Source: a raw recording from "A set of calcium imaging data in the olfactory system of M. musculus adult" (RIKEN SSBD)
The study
The authors use in vivo two-photon GCaMP imaging at several levels of the adult mouse olfactory system (sensory neuron cell bodies, their axon terminals in glomeruli, mitral/tufted cells) to compare activity during nasal airflow and during odors at several dilutions.

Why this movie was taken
It is one recording of that collection, not chosen for its content. It shows the olfactory bulb of a living, tracheotomized mouse; GCaMP3 (brighter when calcium rises) is in mitral/tufted cells, with dendrites in glomeruli (inferred). Odor: valeraldehyde, 1:100 (inferred from the file name). Artificial sniffing, about one cycle per 0.6 s (inferred). Stimulus times are not recorded; onset near 55 s is inferred from signal timing in sampled trials of the series, and the end is unknown. Both panels show the same 509 x 509 µm field. Left: fluorescence, fixed contrast. Right: dF/F against the 48-53 s mean, blurred 4 µm: black no change, red +30%, yellow +80%, white +150% or more, blue -25%, cyan -50%. 88 frames, 0.429 s apart, 39.9 to 77.3 s of an 81 s recording. A 3-frame running mean blurs timing; sniffs are not resolved, and flicker or banding may be aliasing. No motion or bleaching correction; detector offset not subtracted.

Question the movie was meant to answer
Does mitral/tufted cell calcium change around the inferred odor time and, if so, where, in which direction and for how long?

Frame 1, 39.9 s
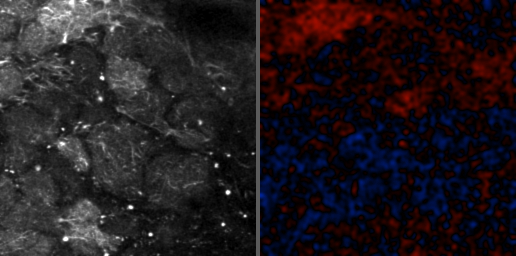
Mitral and tufted cells, the output neurons of the olfactory bulb, fill this field with their apical dendrites, which branch into tufts inside glomeruli. These are the rounded, finely fibrous territories, many about 100 µm across. The dark gaps between them probably hold unlabelled juxtaglomerular cells, glia and vessels. From other work, axons of sensory neurons expressing one receptor type converge on each glomerulus and release glutamate onto the tufts. External tufted cells amplify that input, while periglomerular and short-axon cells restrain it within and between glomeruli. GCaMP3 therefore reports a balance: excitation raises dendritic calcium, and inhibition can lower it if the cells are already active. Valeraldehyde, an aldehyde, should engage some receptors and not others, so the test is which glomeruli rise, fall or stay unchanged.

About 15 s before the inferred odor onset, the tufts appear to be at rest or weakly driven by the artificial airflow. Some glomeruli are brighter, but this may reflect more indicator or denser dendrites rather than more activity. Departures from baseline are small, and the weak rise and fall meet along a nearly straight line that cuts across glomerular borders. Sniff-locked calcium sampled during the line scan could produce that, so I would not read it as glomerulus-specific activity.

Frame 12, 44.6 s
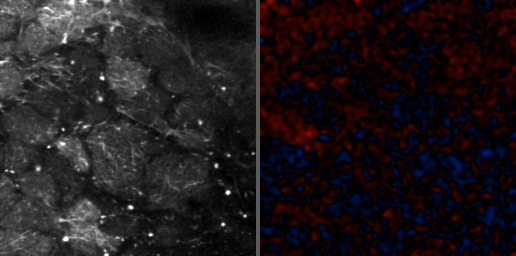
The mitral and tufted cells stay near rest, with no sustained calcium rise in any glomerulus about 10 s before the inferred odor onset. The broad rise and fall that met along a straight line at 39.9 s is gone within about a second. Later weak patches come and go across glomerular borders, which supports reading that split as sampled sniff-locked activity or noise.

One difference fits the anatomy better: tufts in the large glomerulus at lower right sit slightly below baseline, most clearly from 42.5 to 43.8 s, then largely recover. Its cells may briefly have received less airflow-driven input or more local inhibition, but slow aliasing or a small focus shift could do the same. The left-hand glomerulus that is weakly raised at 44.6 s is equally uncertain. Fluctuations this small set the background that an odor response must exceed in both size and duration.

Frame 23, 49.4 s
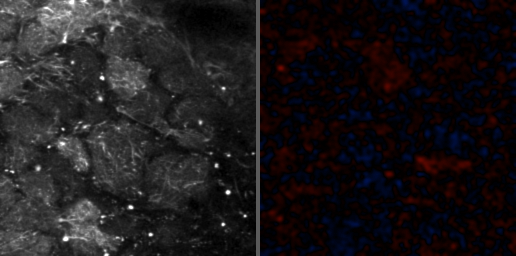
The mitral and tufted cells still show no sustained calcium rise about 6 s before the inferred odor onset, but some of their small fluctuations now look tied to particular glomeruli. Tufts in the bright glomerular cluster at the bottom left rise weakly near 45.5, 46.8 and 48.5 s and fall back between. The left-hand glomerulus raised at 44.6 s is weakly up again at 47.6 and 48.5 s, so its earlier signal was probably not just noise.

At 49.4 s the bright upper-central glomerulus is slightly raised. So is a flat strip within the large lower-right glomerulus, bounded by its sides but cut straight across its tufts. Sniff-driven calcium caught partway through the line scan would look like this, so airflow probably drives these cells weakly, with aliasing slowing the apparent rhythm. The diffuse dip across central and upper tissue near 48.5 s ignores glomerular borders and has mostly gone by 49.4 s, so it is poor evidence for inhibition.

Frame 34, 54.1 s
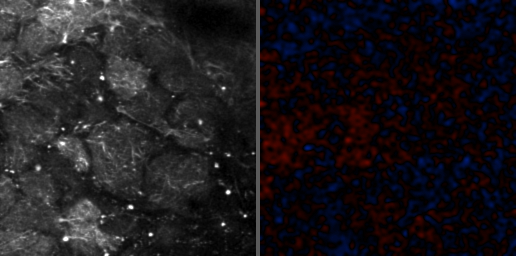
The mitral and tufted cells still show no sustained response up to about 1 s before the inferred odor onset. Tufts in the bright upper-central glomerulus are weakly up at 49.4 s, down by 50.2 and 51.9 s, up again at 52.4 s and down at 53.2 s. Repeated changes confined to one glomerulus strengthen the case for airflow-driven calcium, probably slowed by aliasing. The large lower-right glomerulus swings from the raised strip of 49.4 s to slightly below baseline from 51.1 to 52.4 s. As this interval largely supplies the baseline, such dips are relative to its mean and do not establish inhibition.

At 54.1 s, tufts in the left-hand glomeruli and the upper part of the large central one rise weakly together, after being near or below baseline. Shared airflow drive could do this, as could odor arriving slightly early; the rise is no larger than earlier fluctuations, so only persistence or growth would favor odor.

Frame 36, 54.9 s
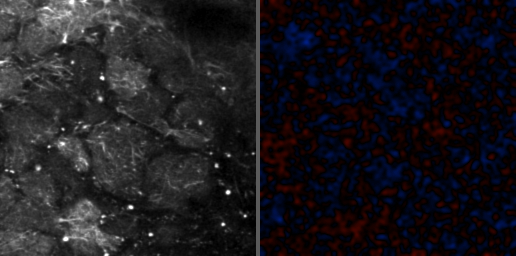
The mitral and tufted cells have not begun a sustained response by 54.9 s, right at the inferred odor onset. The shared rise in the left-hand and central glomeruli at 54.1 s does not grow. By 54.5 s it has shrunk to the upper edge of the central glomerulus and part of the left-hand group, and by 54.9 s only a weak remnant is left, mainly at the far left. That argues against odor arriving early and favors a passing airflow-driven fluctuation.

Tufts in the bright bottom-left cluster rise weakly at 54.5 s and are fading at 54.9 s, repeating their earlier behavior. Upper-left tufts stay slightly below baseline, and part of the upper-central region dips by 54.9 s. Different glomeruli being up or down at once could reflect different sniff phases, or one rhythm sampled at different moments of the scan. Dips this small and brief do not establish inhibition.

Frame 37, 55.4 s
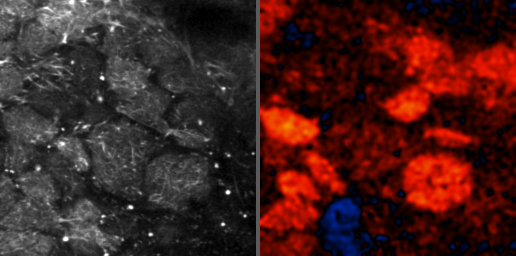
The odor response has probably begun: within one frame, mitral and tufted cells in several glomeruli raise their calcium together. Tufts in the large lower-right glomerulus, the one just below the bright upper-central glomerulus, and several left-hand glomeruli rise by roughly 30-40%, far above earlier fluctuations and filling whole glomeruli. Valeraldehyde has probably reached sensory neurons whose glutamate release drives these tufts. The large central glomerulus and the bright upper-central one gain only about 10% and 6%, as expected if their receptors respond poorly or inhibition offsets the input. The upper-right rise is more diffuse, and the dim baseline there may exaggerate it.

In contrast, tufts in the bright bottom-left cluster fall by about 10% while their neighbours brighten. A focus shift would be unlikely to pick out one territory. Periglomerular or short-axon cells may be suppressing cells already driven by airflow, which would fit the cluster's earlier weak rises. Reduced sensory drive is at least as plausible: in other work, calcium suppression in mitral/tufted cells nearly always came with reduced glutamate input [PMC8059884]. The running mean blurs which change came first, and persistence remains to be tested.

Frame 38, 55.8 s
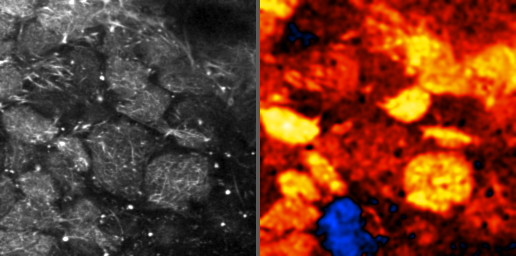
The mitral and tufted cells are strengthening the odor response. The glomeruli that rose at 55.4 s roughly double their gain to about 65-95%, strongest in the left-hand glomerulus. Growth in the same territories supports sustained receptor-specific input, probably amplified by external tufted cells, though the running mean would turn even an abrupt onset into such a ramp.

Weaker responders now join. In the dim upper-left glomerulus, coarse dendritic branches and surrounding tufts rise about 30%. The large central glomerulus gains about 20% and the bright upper-central one about 16%, well outside their earlier fluctuations of a few percent. Lower-affinity receptors or lateral excitation could recruit these cells; out-of-focus fluorescence from strong neighbours could contribute to the diffuse part. Gains still differ several-fold between adjoining glomeruli, so the response remains selective.

The bottom-left cluster falls further, to about -15%, and the drop extends down its tufts. Deepening alongside its neighbours' excitation fits odor-evoked inhibition, although reduced sensory input could also lower calcium.

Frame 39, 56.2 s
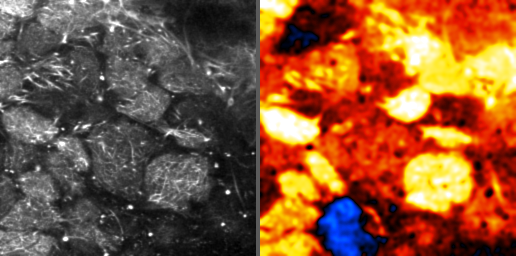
Mitral and tufted cells are still raising their calcium, in the same glomeruli as before. Tufts in the left-hand glomerulus and the one below the bright upper-central glomerulus reach about 130-140%, and those in the lower-right one exceed 100%. Gains have climbed in roughly equal steps since 55.4 s, just what the three-frame mean would make of one abrupt onset; only growth beyond this frame would show slower recruitment.

Cells in the upper-left glomerulus with coarse dendrites climb to about 60%, the large central glomerulus to about 30% and the upper-central one to nearly 25%. The dim glomerulus wedged between strong responders on the right gains only about 15% and keeps sharp edges, so scattered light explains little and input looks glomerulus-specific.

The bottom-left territory keeps falling, to about -20%, in steps that mirror the excitation; its suppression probably began at the same moment, or nearly so. In another upper-left glomerulus a small patch of tufts sits slightly below baseline while the rest of the territory rises by less than 10%. Weak sensory input partly cancelled by local inhibition could produce that mixture, though the patch was already slightly low before onset.

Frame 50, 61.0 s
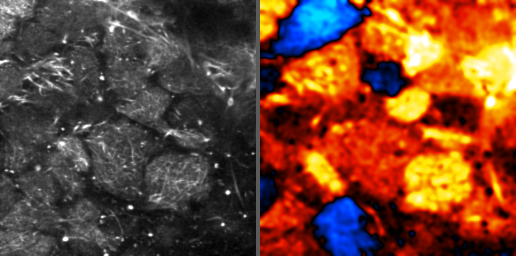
The odor response has split into different time courses, so mitral and tufted output now depends on the glomerulus. Calcium grows until about 57.1 s, with the lower-right tufts reaching about 130%, a gain the running mean alone would not give; slower recruitment or GCaMP3 kinetics could. The left-hand glomerulus, among the strongest, then sinks, fastest around 59 s, and is near baseline by 61.0 s. The bottom-left responders also fade, while the lower-right and coarse-dendrite glomeruli lose much less. Such selective loss suggests receptor adaptation or delayed inhibition, though falling odor concentration could silence less sensitive receptors first.

Two territories reverse from weak excitation to suppression. The upper-left one, about 8% up until 56.6 s, sinks from 57.1 s across its whole area to nearly -40%, passing the steady bottom-left territory at about -20%. The upper-central glomerulus peaks near 28% at 56.6 s and slides to about -5% by 61.0 s. Such gradual, bordered declines beside stable dendrites point to slowly building inhibition or a slow loss of sensory drive more than to a focus shift. In other work suppression of these cells usually came with reduced glutamate input [PMC8059884].

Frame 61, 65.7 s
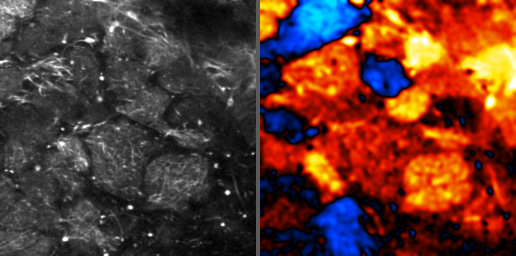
Mitral and tufted cells are now losing excitation slowly while inhibition, or lost input, holds or deepens. About 10 s after the inferred onset there is no abrupt, shared fall that would mark odor offset. Tufts in the lower-right glomerulus ease from roughly 80% to 55%, while those at upper right and in the small elongated territory beside the large central one hold better. Such persistence probably needs continuing drive, as GCaMP3 signals normally decay within a second or so. The weaker bottom-left responders lose most of their remaining signal after 64.0 s.

The once strongly excited left-hand glomerulus reaches baseline by 61.8 s and then drifts only slightly under it, to -8% in its core at 65.7 s. Falling odor concentration alone would not explain a true undershoot; delayed inhibition, or adapted sensory neurons losing their airflow response, could. The dip is shallow, barely larger than pre-odor fluctuations, but lasts longer. Suppression in the upper-central territory deepens to about -17%, whereas the upper-left and bottom-left dips stay near -40% and -20%. A thin process brightening beside the upper-left dip may reflect slight focus drift or its own calcium, but drift poorly explains such territory-specific time courses.

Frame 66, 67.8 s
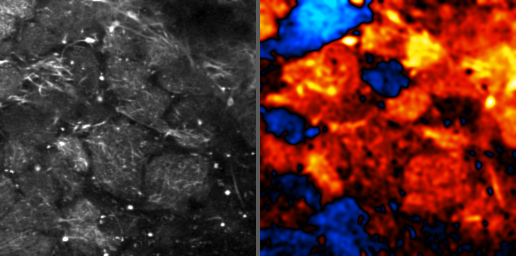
The odor drive is probably ending: after holding nearly steady to 67.0 s, mitral and tufted cells in several excited glomeruli lose calcium together by 67.8 s. Tufts in the lower-right glomerulus fall from about 50% to 25%, the glomerulus below the upper-central one from about 65% to 40%, and upper-right and far-right responders also drop. This is the shared fall missing earlier, about 12 s after onset; the running mean smooths its start, and GCaMP3 decay would slow it.

Suppressed cells meanwhile begin to recover: the upper-central dip shrinks by about half to -8% and the bottom-left one to about -12%. Excitation and suppression relaxing toward baseline at once fits loss of a common odor drive better than general dimming. The upper-left suppression stays near -40%, the left-hand glomerulus remains slightly below baseline, and the weak responders along the bottom-left edge slip under it. Lasting inhibition or slowly recovering sensory neurons could explain these laggards. The elongated territory beside the large central glomerulus falls more gently, from about 60% to 47%, and the coarse dendrites hardly change, so offset is also glomerulus-dependent.

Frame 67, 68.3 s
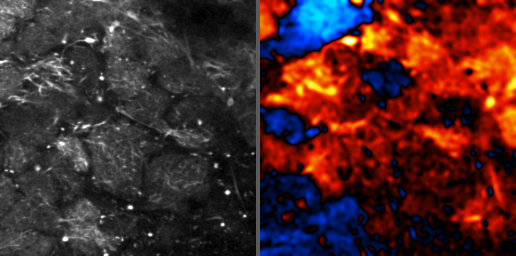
The mitral and tufted cells continue to lose their shared odor drive, which strengthens the case that the fall at 67.8 s was the start of offset. Tufts in the lower-right glomerulus drop from about 25% to 8%, and those below the upper-central glomerulus from roughly 40% to 17%; the strongest upper-right patch weakens too, and the elongated territory beside the large central glomerulus now falls with them, from 47% to 33%. Going from about 50% to near baseline in little more than a second fits GCaMP3 decay after sensory glutamate release falls, though the running mean blurs the rate.

The coarse-dendrite territory splits. Its finer tufts fall from about 30% to 20%, whereas its thick branches hold near 44%. Prolonged firing or slower calcium clearance in thick dendrites could explain this, but slight focus drift would also show up most along bright processes.

Weakly excited tufts at the bottom-left edge now slip to about -10%, perhaps as inhibition outlasts excitation. Upper-left suppression still holds near -40% while the upper-central dip keeps shrinking, so the upper-left one does not simply track odor drive.

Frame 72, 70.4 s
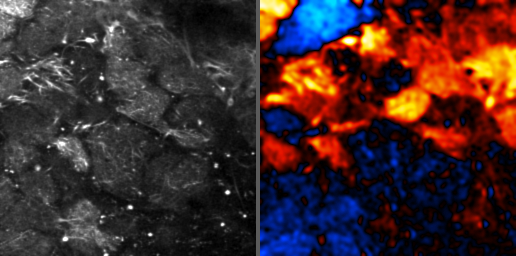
The mitral and tufted cells now diverge instead of all relaxing to rest: some recently excited glomeruli fire up again while others settle at or below baseline. Tufts in the glomerulus below the upper-central one climb steadily from about 17% to 65%, filling the whole territory and visibly brightening. The glomerulus at the upper-left corner climbs from about 30% to over 100%, and the one just above the upper-central glomerulus from 60% to 80%. Far-right tufts and the neighbouring upper-right glomerulus also regain strength by 69.1 s. The growth outlasts the running mean, suggesting a slow process such as release from inhibition or sensory input returning as odor clears.

Over the same interval, tufts in the large central and lower-right glomeruli slip just below baseline, by less than 5%, and the elongated territory beside the central one empties from 33% to baseline. Lost drive alone would do this; renewed odor should probably have re-excited these cells too. The shared fall at 67.8-68.3 s was therefore not a simple return to rest, and odor end stays uncertain.

The upper-central dip lifts, briefly overshooting to about +8% at 69.5 s, then weakly returns in part of the glomerulus; upper-left suppression persists near -35 to -40%.

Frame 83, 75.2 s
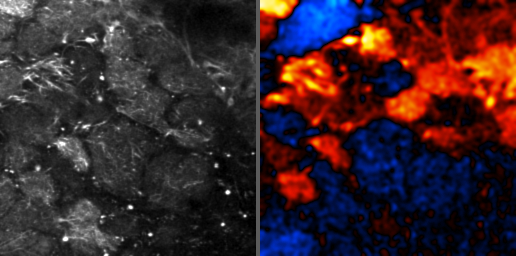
The mitral and tufted cells are still in glomerulus-specific slow activity about 20 s after the inferred odor onset, and one group that had fallen silent now starts a second excitation. Tufts in a glomerulus just above and beside the bright bottom-left cluster rose to about 80% at odor onset and were back at baseline by about 65 s. They begin this interval about 5% below it, reach it near 72 s, then climb to roughly 25% by 75.2 s, brightening within a clear border. A slow rise from below baseline suggests rebound as inhibition lifts, or airflow-driven sensory input returning as its receptors recover from adaptation.

The earlier rebound is meanwhile subsiding: tufts below the upper-central glomerulus ease from about 65% to 40%, so that rise was transient. Tufts below the left-hand glomerulus fade too. Shared new odor drive is therefore unlikely.

Tufts in the large central glomerulus sink more uniformly, to about -8%, while suppression at the bottom left shrinks toward the corner. Upper-left suppression at last begins to lift, from about -35% to -26%. Thin processes standing out at upper right may reflect slight focus drift, though fixed bright puncta nearby keep nearly constant brightness, so drift is probably small.

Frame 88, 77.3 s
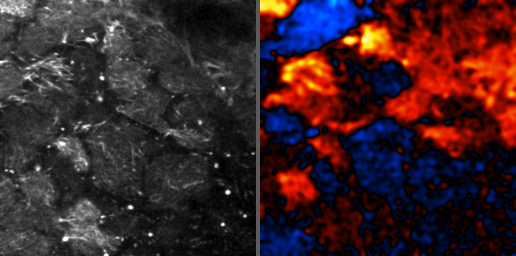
The mitral and tufted cells end the movie still away from their pre-odor state, about 22 s after the inferred onset, with slow drift toward baseline. Tufts below the upper-central glomerulus ease from about 40% to 25%, and their upper-right and far-right neighbours fade slightly, so the rebound continues to decay. The late riser above the bright bottom-left cluster levels off near 28%, which fits drive settling at a new level rather than a growing response.

Inhibition, or lost airflow input, also lifts unevenly. The longest-lasting suppression, at the upper left, shrinks to about -20%, roughly half its depth, across the whole territory, so it is reversible rather than a permanent loss of signal. Lower-right tufts approach baseline, and the large central glomerulus stays near -7%. The bright bottom-left cluster, among the first suppressed, is back around baseline.

Coarse dendrites and the glomerulus at the upper edge of the upper-central one remain high. A single process sharpening inside the wedged right-hand glomerulus hints at slight focus drift, so not all lasting process-like signal need be calcium. The well-supported answer is rapid glomerulus-specific excitation and suppression, followed by divergent recovery; how long it lasts is unresolved.

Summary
Each glomerulus collects sensory axons expressing one receptor type, and local interneurons adjust how that input drives mitral and tufted cells. Their GCaMP3 signal therefore reports the balance of excitation and inhibition. From 39.9 to 54.9 s these cells showed only weak, passing fluctuations; in the upper-central and bottom-left glomeruli they recur about every 1.5 s, as aliased 0.6 s sniffs would. At 55.4 s several glomeruli rose together while the bright bottom-left cluster fell, reaching about -20% by 56.2 s as the strongest tufts gained 130-140%. Time courses then split. The left-hand glomerulus was near baseline by 61.0 s and later slightly below it, and lower-right tufts stayed active until a fall at 67.8-68.3 s. The upper-left and upper-central glomeruli reversed from weak excitation to suppression, reaching nearly -40% and about -17%. Tufts below the upper-central glomerulus re-excited from 17% to about 65% by 70.4 s, as did several others, then declined; a glomerulus that responded at onset and fell silent rose again by 75.2 s. At 77.3 s bottom-left suppression had lifted and upper-left suppression had halved, but several territories remained off baseline.

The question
Yes: mitral and tufted cell calcium changes around the inferred odor time, in both directions and glomerulus by glomerulus. The frames at 54.9, 55.4 and 56.2 s show this clearly: whole glomeruli rise while the bottom-left one falls. Two further trials of the same odor and field repeat the onset, the 68 s fall and nearly the same map, so the pattern is stimulus-locked rather than spontaneous. Duration is answered only partly. Much excitation lasts about 12 s, but some ends sooner, and some signals persist at 77.3 s, about 22 s after onset. The movie cannot prove odor causation or offset, because stimulus times are unrecorded and there is no air control. Nor can it separate synaptic inhibition from lost sensory input; in other work, suppressed calcium in these cells nearly always came with reduced glutamate input [PMC8059884]. Stable bright puncta argue against a large focus shift, though slight drift could affect thin processes.

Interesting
1. The left-hand glomerulus loses a gain of about 140% within 5 s and ends slightly below baseline while lower-right tufts stay excited. Delayed inhibition or receptor adaptation could do this; habituation after long odor exposure has been traced to the sensory neurons in other work [PMC4585128]. The loss is clear; the cause is uncertain. Imaging sensory terminals in the same glomerulus, then mitral/tufted cells during local GABA-receptor block, would separate them.

2. Suppression takes two forms: bottom-left tufts fall at once and recover after 67 s, whereas upper-left tufts first rise weakly, decline from 57.1 s to nearly -40%, and begin to recover only after about 72 s. This may reflect different inhibitory circuits or lost airflow input. I am confident of the time courses, which recur in both other trials. Imaging glutamate and calcium together in these glomeruli, with and without airflow, would test the cause.

3. Tufts below the upper-central glomerulus re-excite after 68.3 s while lower-right tufts stay silent. Release from inhibition or returning sensory input is possible. The rebound occurs at nearly the same time in both other trials, which makes a link to odor offset likely but not proven. Measuring odor concentration while varying pulse length would show whether the rebound follows offset.

